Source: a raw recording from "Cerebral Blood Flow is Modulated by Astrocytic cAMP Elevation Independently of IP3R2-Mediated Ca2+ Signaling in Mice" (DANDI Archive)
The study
The authors ask whether a rise in cAMP in mouse cortical astrocytes, which wrap brain blood vessels, changes vessel diameter, and whether this needs calcium release through IP3R2. In the test mice, astrocytes express bPAC, a bacterial enzyme that makes cAMP under blue light.

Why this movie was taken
It is one of many recordings, from the control group compared with bPAC mice; it was not chosen for what it shows and may be uneventful. Female C57BL/6J mouse, about 10 weeks, awake; somatosensory cortex from above, one-photon macroscope. Left: fluorescence of a red astrocytic calcium indicator, brighter when calcium rises; vessels are dark and single cells are not resolved. Right: smoothed brightness change from the first 14 s, mid-grey for none, black -20%, white +20%. Blue light was on from 14.2 to 15.2 s; the even flash then is light leaking into the camera. The clip runs 0 to 89.4 s, 150 frames 0.6 s apart, each averaging 3 raw frames, an excerpt of a longer recording. Blood volume, movement and bleaching also change brightness; motion and bleaching are uncorrected. Spatial scale not recorded; the view may be rotated or mirrored.

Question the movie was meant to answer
In a control mouse, does the astrocyte calcium signal change around or after the blue-light pulse, and if so, when and where?

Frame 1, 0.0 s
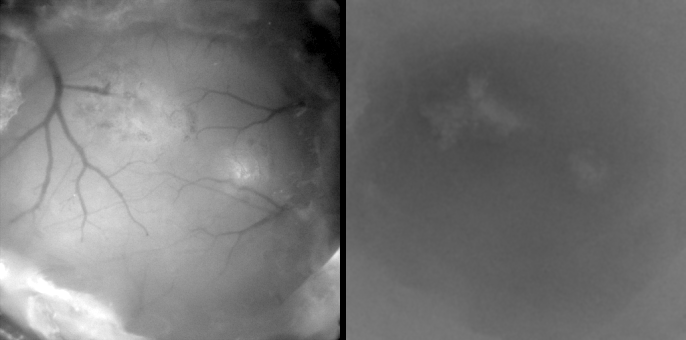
The system is the gliovascular unit of awake mouse somatosensory cortex. Pial vessels branch over the surface, appearing dark because blood absorbs light, while beneath them a continuous sheet of astrocytes wraps vessels with endfeet and carries the calcium indicator. From other work, astrocyte calcium rises largely through IP3R2 release from internal stores, often driven across wide cortical areas by noradrenaline during arousal or movement. In bPAC mice, blue light would raise astrocytic cAMP; this control animal tests what the light pulse does without that enzyme.

At this moment, before any pulse, the astrocyte signal over most of the exposed cortex sits several percent below its own 14 s average, most clearly in the central tissue. The signal must therefore be higher at some other time in the baseline. Bleaching alone would make the first frame brighter, not dimmer, so a low calcium state before a spontaneous rise is plausible, though blood volume or lamp drift could contribute. The deficit is smaller in the mottled bright patches and toward the window's rim, which argues against a purely uniform lamp change; those patches probably hold fluorescence that follows astrocyte calcium less closely. A single frame cannot settle this.

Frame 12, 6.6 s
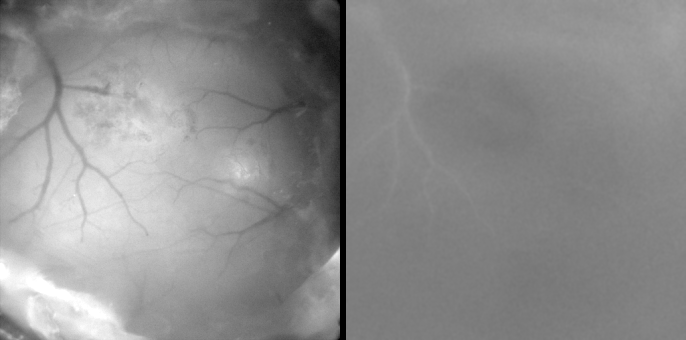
The cortex leaves its low state abruptly: after about 5 s of nearly steady signal, brightness climbs by roughly 5 to 7% between 5.4 and 6.6 s, to about the baseline average. No blue light has been given, so this is spontaneous. A synchronous astrocyte calcium rise, probably driven by arousal or movement, could explain it, and the tissue around the mottled patches rises more than the patches do, erasing their earlier contrast. But the rim and upper margin of the window brighten first, already up about 3% at 6.0 s, so the earliest change is probably movement or blood volume rather than calcium.

The large branching pial vessel and its daughters now stand out as brighter than their baseline average, while the opposite vessels barely do. The trunk's dark profile also narrows by about 5%, whereas the daughters stay within 1%. A brief constriction or compression that empties the trunk of absorbing blood fits this, although a slight shift of the brain at onset could contribute. The same tree brightened faintly at 2.4 to 3.0 s without narrowing and without a sustained tissue rise, so brightening alone can be a smaller event.

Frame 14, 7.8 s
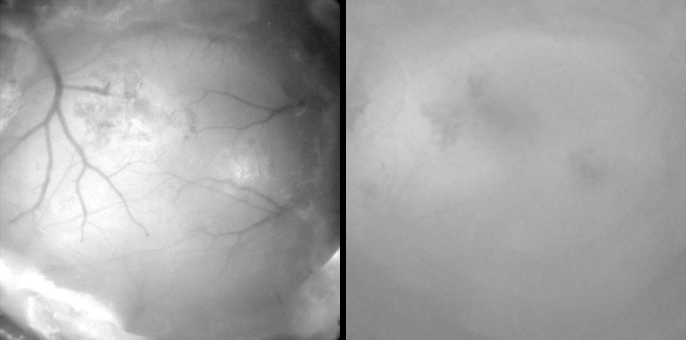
The astrocyte network is now entering a broad spontaneous calcium rise, still more than 6 s before the blue light. Exposed cortex climbs steadily from about its baseline average to roughly 7% above it, and to about 11% in the tissue around the large branching vessel, which rises most. The mottled patches, the smaller bright patch and a diffuse area beside the mottled one rise too, by about 5 to 6%, so they lag only against the strongly rising tissue around them. A lamp change would scale all of these together, and the rim now gains less than the cortex, so a real calcium signal is the better reading, probably driven by noradrenaline during arousal or movement. The patches may add fluorescence that does not follow calcium and so dilute the change.

The vessel tree's relative brightening fades as the tissue rises, and its lower branches now look slightly darker than their surroundings. The trunk's dark profile is still about 5% narrower than usual, so the narrowing outlasts the brightening. Constriction or compression of the trunk at onset is plausible; movement could contribute.

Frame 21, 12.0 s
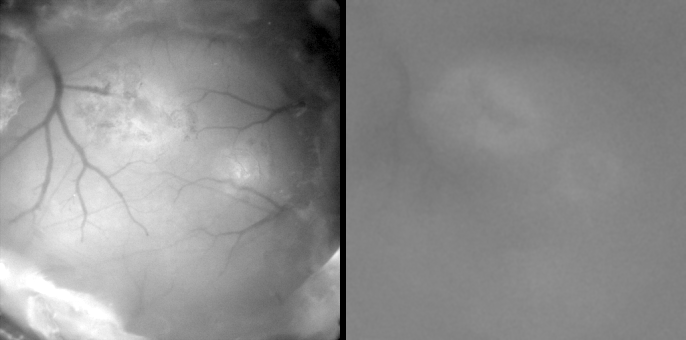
The astrocyte calcium rise peaks across the whole exposed cortex and then collapses, still about 2 s before the blue light. The territory around the large branching vessel reaches about 15% above the baseline average at 9.0 s, tissue bordering the mottled patches 13 to 14% at 9.6 s, and most other cortex about 10%. The mottled and small patches look dark only by contrast: they reach roughly 8 to 11%, much like cortex farther from the tree. They therefore respond, or receive scattered light from tissue that does, but less than their immediate neighbours.

From 9.6 s the large vessel tree turns darker than its surroundings, most sharply near 10.2 s, while the opposite vessels hold. Its trunk, about 5% narrower than usual at 7.2 to 7.8 s, becomes roughly 3% wider by 10.2 s and stays wide. Darkening and widening together favour delayed filling with absorbing blood, as in arousal-linked dilation, over a calcium effect; movement is not excluded. The rim and the tree's territory fall first, the territory slightly below average by 12.0 s, while tissue around the patches stays about 2% up. So rapid a fall probably combines calcium recovery with blood-volume absorption.

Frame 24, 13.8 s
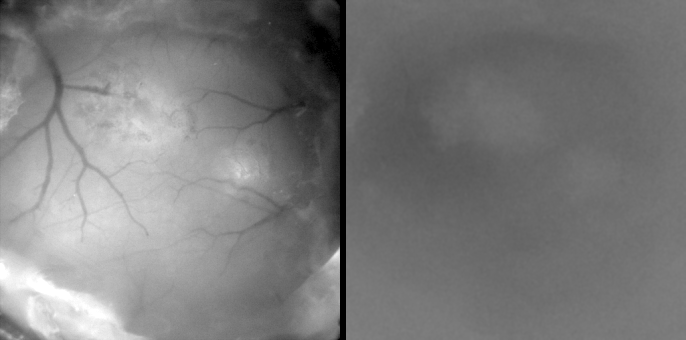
The astrocyte network completes its spontaneous cycle and is back in a low state just before the blue light. Signal falls steadily across the exposed cortex, from near the baseline average to roughly 3 to 6% below it, lowest in the territory around the large branching vessel. That territory had risen most, and it now falls furthest. The mottled patches and the tissue bordering them fall less and again stand out as relatively bright, and the narrow core among them blends in as its surroundings drop. The contrast reflects a smaller or later fall there, not an absence of one.

The vessel tree's extra darkness fades into the falling tissue, yet its trunk remains about 2 to 4% wider than usual. It has probably not yet emptied, and some of the added blood may be shared by the parenchyma, where absorption could deepen the calcium decline. Since the average includes the spontaneous peak, these negative values need not mean calcium is below rest. The pulse will arrive on a falling signal, so a later change need not be caused by light.

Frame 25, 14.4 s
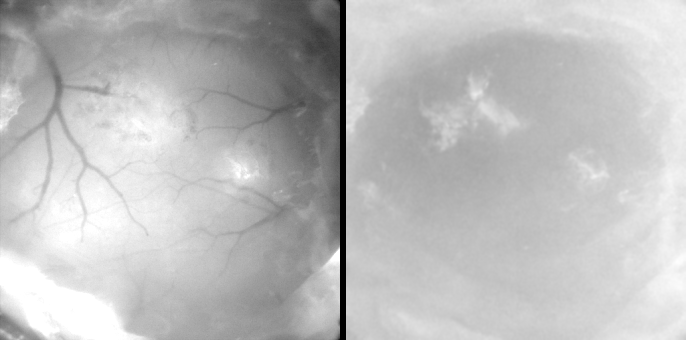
The blue light is now on, and the astrocytes' own calcium response cannot be read. The whole field jumps within one 0.6 s frame, from a few percent below the baseline average to roughly 7 to 11% above it across exposed cortex, and higher still at the rim. Astrocyte calcium would not be expected to step up at once in rim, bone and brain alike, so this is leaked light. The rim's larger percentage mostly reflects its dimmer starting fluorescence, since the light added there is close to that over the cortex.

The leak is not perfectly even, and that is informative about the tissue. The mottled and small bright patches gain roughly a fifth more light than average cortex and show sharp internal texture, so they probably scatter blue light or autofluoresce. Tissue around the large branching vessel and bordering the patches gains least, probably partly because haemoglobin absorbs blue light. Its low level therefore cannot show whether the falling phase of the spontaneous event continues underneath. No vessel diameter change is visible.

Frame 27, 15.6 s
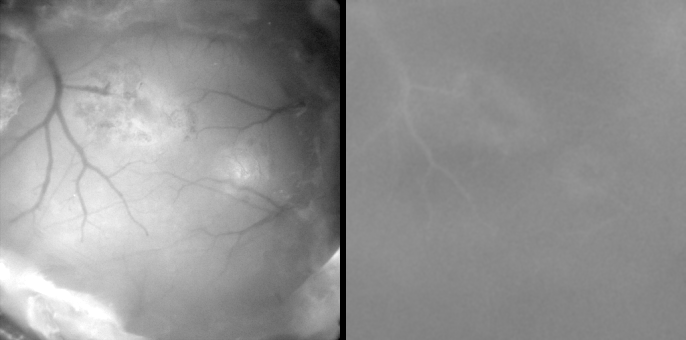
The cortex emerges from the light pulse brighter than it entered. With the leak gone, its rim gradient and sharp patch texture fading together, most exposed tissue sits about 1 to 2% above the baseline average, against 3 to 6% below just before the light. The earlier fall has therefore reversed during or just after the pulse, but the field is nearly uniform out to the rim, so this is not clearly astrocyte calcium. In other control recordings that show no early rise, the signal still sits about 1.5 to 2.5% high just after the pulse, so part of this step may be residual light or the indicator. One red indicator, R-GECO1, is known to brighten after blue light with a half-life under 1 s (PMC3586699).

The large vessel tree again becomes brighter than its surroundings from 15.0 s, with the opposite vessels only faintly so, and its trunk narrows by about 3%, having been slightly wide before the pulse. This resembles 6.6 s, when a spontaneous rise began, so a new arousal or movement episode is plausible, perhaps a startle to the light. Brief constriction or compression of the trunk fits; movement could contribute.

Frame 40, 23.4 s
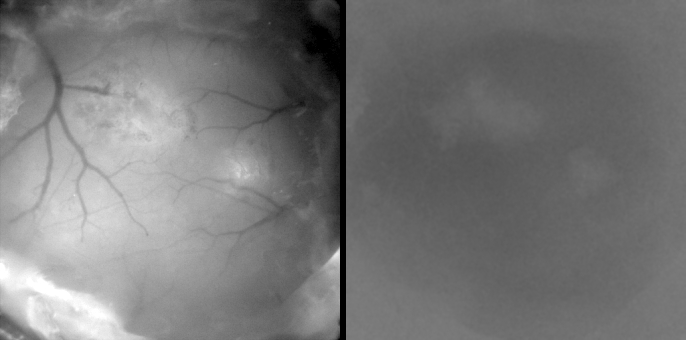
The astrocyte network runs a second rise-and-fall cycle resembling the one before the light. Exposed cortex climbs to roughly 5% above the baseline average by 16.8 s, dips at 18.0 s, peaks near 6 to 8% at 19.2 s, then falls quickly to 4 to 6% below by 23.4 s. Bone beyond the window changes less, so this is not simply lamp drift. The peak is only about half the spontaneous one, and the animal lacks bPAC, so an arousal or movement episode is plausible; one trial cannot say whether the light startled the mouse or merely coincided.

The large vessel tree also repeats its sequence. The trunk's dark profile is about 5% narrower than usual at 16.2 to 16.8 s, then the tree darkens, most at 20.4 to 21.0 s, while the trunk becomes 2 to 3% wider. This recurrence favours constriction or compression followed by blood filling, whose absorption probably deepens the decline, although movement remains possible. The mottled patches swing somewhat less than the tissue bordering them, which rises strongly, but much like other cortex. So full a reversal argues against lasting light-induced brightening of the indicator.

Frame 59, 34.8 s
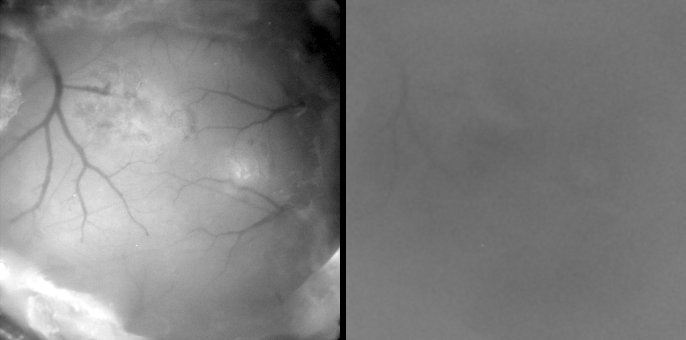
The astrocyte network stays low for several seconds, then begins a third, weaker rise. Exposed cortex deepens to roughly 7 to 9% below the baseline average at 28.8 s, after a brief partial recovery near 25.8 s. It then recovers to about 2% below by 33.0 to 33.6 s, and slips to about 3% below by 34.8 s. Bone beyond the window swings less, and the territory around the large vessel tree gains most while tissue bordering the mottled patches stays lowest, so local calcium probably contributes. Because a similar cycle ran before the light, this one is better read as ongoing arousal or movement than as a light response. Its lower crest mostly reflects a weaker event, with some absorbing blood or bleaching possible.

The tree is again relatively bright at 31.2 s, when its trunk narrows briefly by about 5%, and dark at 34.2 to 34.8 s at its usual width. It also brightened at 25.2 s, but without clear narrowing and with only a small tissue gain. Narrowing of the trunk therefore marks onset better than brightening does, which fits brief constriction or compression; movement could contribute.

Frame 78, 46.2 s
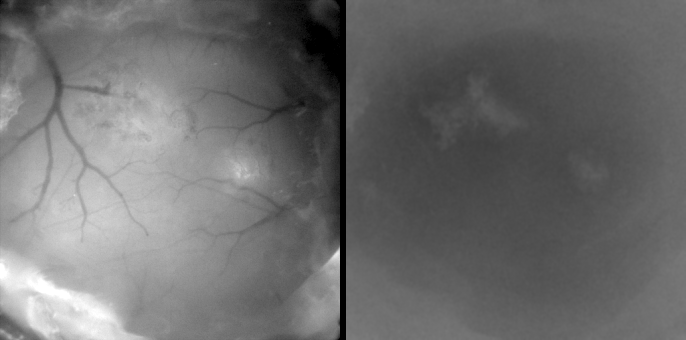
The astrocyte network finishes its weak third cycle and settles into a sustained low state, 21 to 31 s after the pulse. Most of the fall is fast: exposed cortex drops from about 3% below the baseline average to 6% below by 36.6 s. It reaches roughly 8% below at 40.8 to 42.6 s, and 10 to 11% near the large vessel tree and the mottled patches, then regains only about 1% by 46.2 s. Calcium returning to a low level after the episode probably contributes, with absorbing blood in the parenchyma possibly adding to the drop.

The mottled and small bright patches reappear because they fall less than the tissue around them, though about as much as cortex farther away. Rim and bone were already a little below average at the start of the clip and are now only about 1% lower, a loss that slow bleaching could explain. Bleaching would also lower the cortical trough slightly, so this low need not mean calcium is below its earlier resting level.

The large vessel tree brightens only faintly and intermittently, with no cortical rise following, and its trunk does not narrow, which favours small movements or blood-volume changes. Nothing here suggests a delayed light response.

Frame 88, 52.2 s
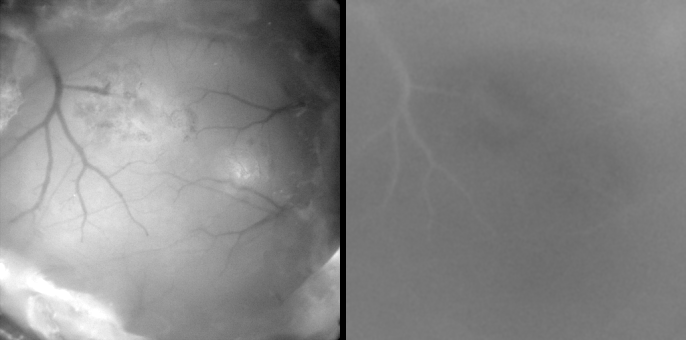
The cortex leaves its low state abruptly, about 37 s after the pulse. For nearly 5 s it stays around 6 to 8% below the baseline average, somewhat lower near the large vessel. Between 51.0 and 52.2 s it climbs about 4 to 6%, to 2 to 3% below, with the large vessel territory ahead and tissue around the mottled patches lagging, which erases their contrast. This closely repeats the spontaneous onset at 6.6 s, so another arousal or movement episode with astrocyte calcium beginning to rise is plausible; a delayed light effect is not needed.

Calcium cannot explain the whole jump, because the rim and upper margin again lead, already at or slightly above average, and the large vessel tree brightens strongly while the opposite vessels stay faint. The trunk's dark profile also narrows, by about 2% at 51.0 s and 6% at 52.2 s, so less absorbing blood through brief constriction or compression is likely; movement may contribute. The tree's fainter brightening at 47.4 to 48.0 s came without narrowing and led nowhere, so brightening alone does not predict a rise.

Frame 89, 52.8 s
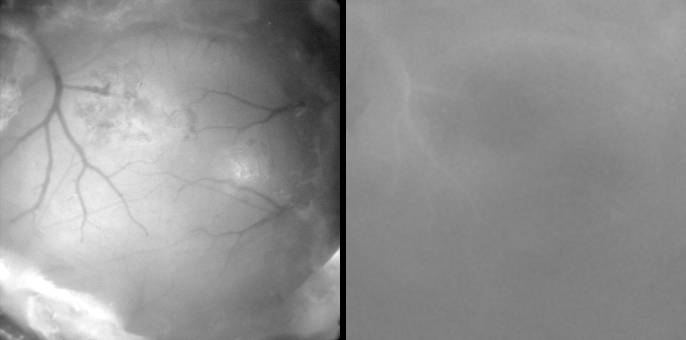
The cortex keeps brightening, so this fourth episode is becoming a real rise rather than a brief vessel flicker like the one at 47.4 to 48.0 s. Within 0.6 s most exposed tissue gains roughly 3%, reaching 1 to 3% above the baseline average. The tissue around the large vessel tree leads within the cortex, while the mottled patches lag near the average and now appear relatively dark. That order matches the early spontaneous rise before the light, which supports astrocyte calcium increasing across the cortex, probably during arousal or movement.

Calcium is still not the whole explanation, because the upper margin of the window stands highest, about 4 to 5% above average. Movement or a change in blood volume probably contributes there.

The vessel tree's relative brightening weakens, especially in its lower daughters, as the surrounding tissue catches up. The trunk's dark profile is still about 3% narrower than usual, so the tree has probably not refilled and the fading contrast comes from the rising tissue.

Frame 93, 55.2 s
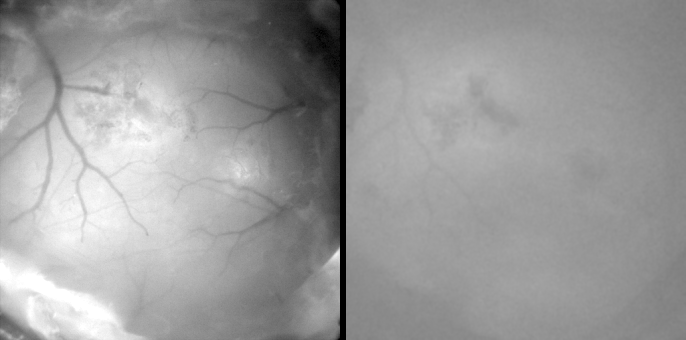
The astrocyte network carries this fourth episode to a full calcium crest, about 40 s after the pulse. The territory around the large vessel tree rises most, peaking near 10% above the baseline average at 54.0 s. It then eases to about 7% by 55.2 s, while the remaining cortex reaches roughly 5 to 6% and nearly holds, so the exposed surface evens out. Bone beyond the window rises less, and the mottled and small bright patches show sharp outlines because they reach only about 4 to 6%, below the tissue around them. That pattern favours indicator in living tissue over lamp drift or movement alone.

The tree again runs from bright in its upper trunk at 53.4 to 54.0 s, through blending in, to faintly dark at 55.2 s. The trunk's dark profile runs in step, about 4 to 6% narrower than usual at first and back to its usual width by 55.2 s. This fits a constricted or compressed vessel refilling with absorbing blood as the crest passes, with movement still possible. The crest exceeds the weak third one, so bleaching does not explain that event's small size. Probably arousal or movement drives this cycle, as before the light.

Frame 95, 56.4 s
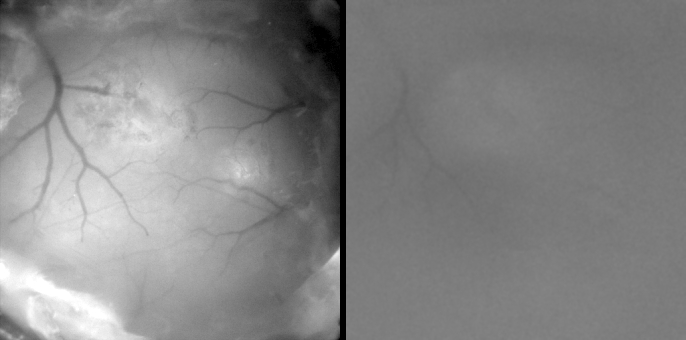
The astrocyte network drops out of its fourth crest within about 1 s, 40 to 41 s after the pulse. Exposed cortex falls from about 5% above the baseline average to about 2% above at 55.8 s and 1 to 3% below by 56.4 s. The patch cores blend in because they fall less than their surroundings, which stay near the average. Within the cortex, the territory around the large vessel tree, which led the rise, also leads and deepens the fall, which fits a local calcium component. The rim and upper margin fell still earlier, reaching about average at 55.8 s, so part of the early loss is not calcium.

Astrocyte calcium usually decays over several seconds, so a loss this fast, which takes about 4% from the rim and 2% from bone, is probably not calcium alone. The vessel tree darkens against its surroundings even as they dim, consistent with more absorbing blood in vessels and parenchyma, although movement could contribute. Its trunk, narrow at the onset of this episode, is back near its usual width; opposite vessels barely change. This repeats the pre-light cycle, so it gives no sign of a light response.

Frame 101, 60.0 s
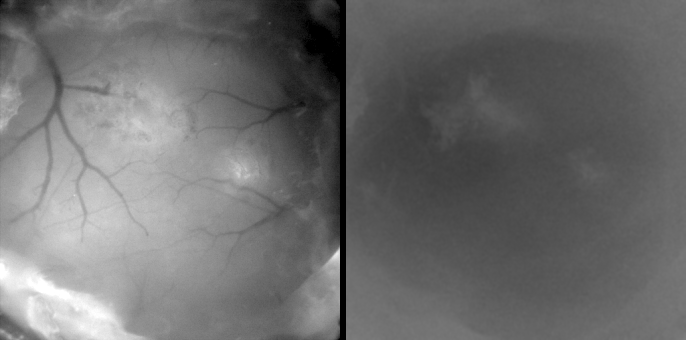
The astrocyte network sinks back into its low state after the fourth episode, about 42 to 45 s after the pulse. Exposed cortex goes from 1 to 3% below the baseline average to roughly 8% below, and about 9% below beside the mottled patches. The fall slows around 58 s, then resumes. Declining calcium probably contributes. Bone and rim lose only a few percent, so a uniform lamp change or bleaching cannot explain most of the drop. The mottled and small bright patches re-emerge sharply, again falling less than the tissue around them.

The large vessel tree reverses from dark to relatively bright by 58.2 to 58.8 s, then fades into the tissue by 60.0 s. It loses less signal than the falling cortex, so it may be emptying of absorbing blood after its earlier filling, while absorption in the parenchyma deepens the decline. A small focus shift remains possible, and no diameter change is resolvable. This trough matches those at 28.8 and 42 s, so it suggests no delayed light response.

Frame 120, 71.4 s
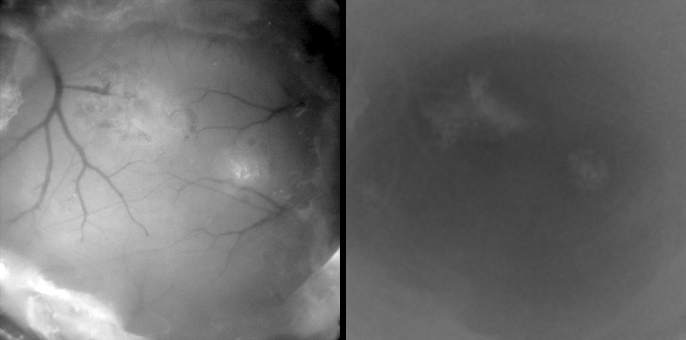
The astrocyte network stays in its low state for the whole interval, 46 to 56 s after the pulse, with no new calcium episode. Exposed cortex sinks slowly from about 7% below the baseline average to roughly 9% below by 66 to 68 s, and to 11 to 12% near the large vessel tree and the mottled patches, then regains about 1% at 70.2 s and levels off. This is the deepest trough so far, below those near 28.8 and 42 s. Another recording of this mouse, anaesthetised and without episodes, drifts down by about 3% over 90 s, so bleaching could explain most of the step from trough to trough. The mottled and small bright patches stand out more sharply because they fall less than the tissue around them. Residual calcium decay or more absorbing blood may add to the loss there.

The large vessel tree brightens faintly near 61.2 s, at 66 to 69 s and at 70.2 s. The first and last coincide with cortical gains under 1%, and the trunk does not clearly narrow. Small movements or minor blood-volume changes could explain this. Nothing suggests a delayed light response.

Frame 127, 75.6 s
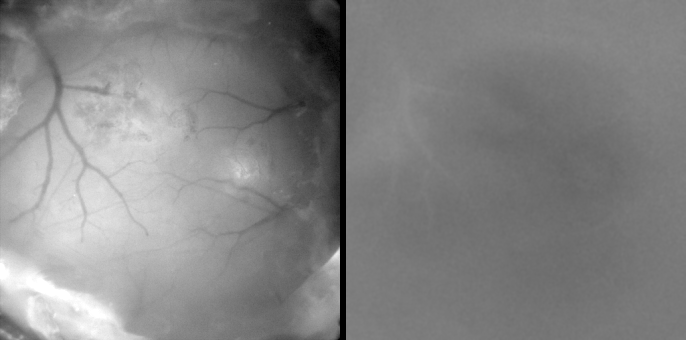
The cortex leaves its longest, deepest low state and begins another rise, about 59 s after the pulse. Exposed tissue holds at roughly 8 to 10% below the baseline average through 73.2 s, then recovers to 1 to 3% below by 75.6 s, mostly in the last 1.2 s. Tissue flanking the large vessel tree leads within the cortex, reaching about average. The mottled patches gain less than their surroundings and lose their contrast, while the region around the small bright patch stays lowest. This order matches the onsets at 6.6 and 52.2 s, so astrocyte calcium starting to rise with arousal or movement is plausible.

The vessel tree brightens and its trunk's dark profile narrows by about 4% from 73.8 s, before most of the tissue gain. Contrast peaks at 73.8 to 75.0 s and fades by 75.6 s, when the trunk is still about 3% narrower than usual. Brief constriction or compression that empties the trunk fits best; movement could contribute. The rim and upper margin also gain several percent, ahead of the cortex, so calcium is not the sole cause. Onsets so far are irregularly spaced and one preceded the light, which argues against a delayed light response.

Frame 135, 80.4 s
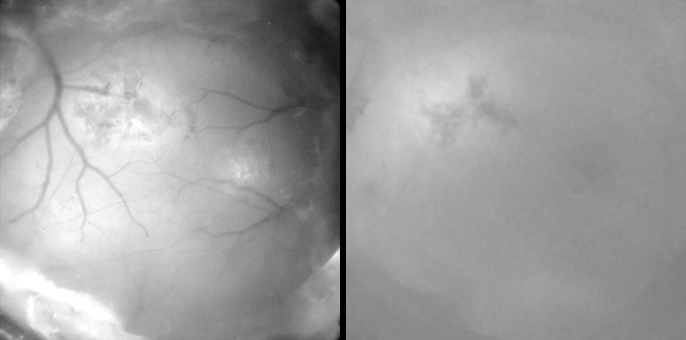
The astrocyte network's brief rise ends, and a much stronger one follows about 64 s after the pulse. The first crests at 76.2 s, about 1% below the baseline average over most cortex but slightly above it around the large vessel tree. Measured from its trough, that is a gain of about 7%, or 12% near the tree, so it was short rather than negligible. Cortex then drops to roughly 5% below average by 78.0 s. Between 78.6 and 80.4 s it climbs about 9%, to 4 to 5% above average across most of the window, and around 11% between the tree and the mottled patches. The patches rise too but stay below their surroundings and sharply outlined, which movement or lamp drift alone would not explain, so astrocyte calcium probably contributes, perhaps with renewed arousal or movement.

The tree again brightens first, at 78.6 s, stays bright at 79.8 s, when its trunk is about 4% narrower than usual, and nearly blends in by 80.4 s. Less absorbing blood through constriction or compression is plausible, with movement possible, and the rim's earlier gain also needs a non-calcium contribution. So long a delay after the pulse, and such similar earlier cycles, favour spontaneous activity.

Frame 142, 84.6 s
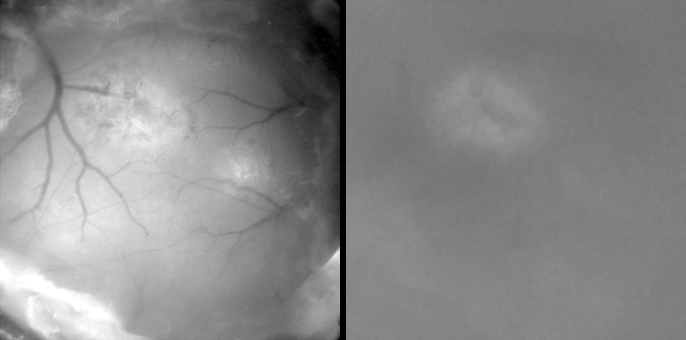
The astrocyte network completes this strong episode, cresting about 66 to 68 s after the pulse and then dropping quickly. Exposed cortex reaches roughly 7 to 8% above the baseline average between 81.0 and 82.8 s, with about 14% between the large vessel tree and the mottled patches. Bone beyond the window rises less, and the patch cores reach about 9 to 11%, below the tissue around them, so astrocyte calcium probably contributes to the crest.

The tree's territory gives up its lead by 82.8 s. Most tissue then falls to about average by 84.6 s, and that territory to about 1% below. Tissue bordering the mottled patches holds longest, still slightly above average. This repeats the earlier order, suggesting stable regional differences in calcium timing or blood supply.

The tree's trunk, about 3 to 4% narrower than usual at 81.0 to 81.6 s, becomes 3 to 5% wider from 82.8 s and turns faintly dark at 84.0 s. Delayed blood filling, probably with dilation, would explain both and helps steepen the fall, though movement could contribute. The match with the pre-light cycle again favours spontaneous arousal or movement over a light response.

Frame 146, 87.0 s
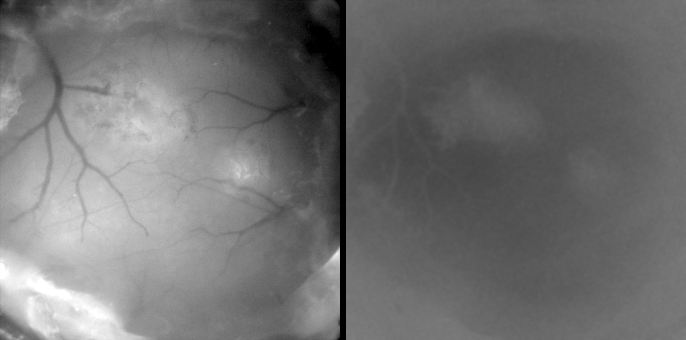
The astrocyte network falls from its strong crest back to a low state, about 70 to 72 s after the pulse. Exposed cortex drops from near the baseline average to roughly 6 to 7% below it, about 8% below between the large vessel tree and the mottled patches, which had led the rise. The fall is quickest up to about 86 s, then slows. Tissue bordering the patches gives up its excess last, so the cores first blend in with it and then, by 87.0 s, the patches stand out as relatively bright. Rim and bone lose only a few percent, so bleaching or lamp drift cannot explain most of the fall; calcium recovery probably contributes.

The vessel tree blends in at 85.2 to 85.8 s, then turns relatively bright from 86.4 s, with opposite vessels barely visible. Unlike at the onsets, its trunk is not narrow but still about 2 to 5% wider than usual, so this brightening does not mark a constriction. More likely the tissue around it is losing calcium signal, or gaining absorbing blood, faster than the vessel does; a focus shift is possible. The repeated ending fits a spontaneous cycle rather than a light response.

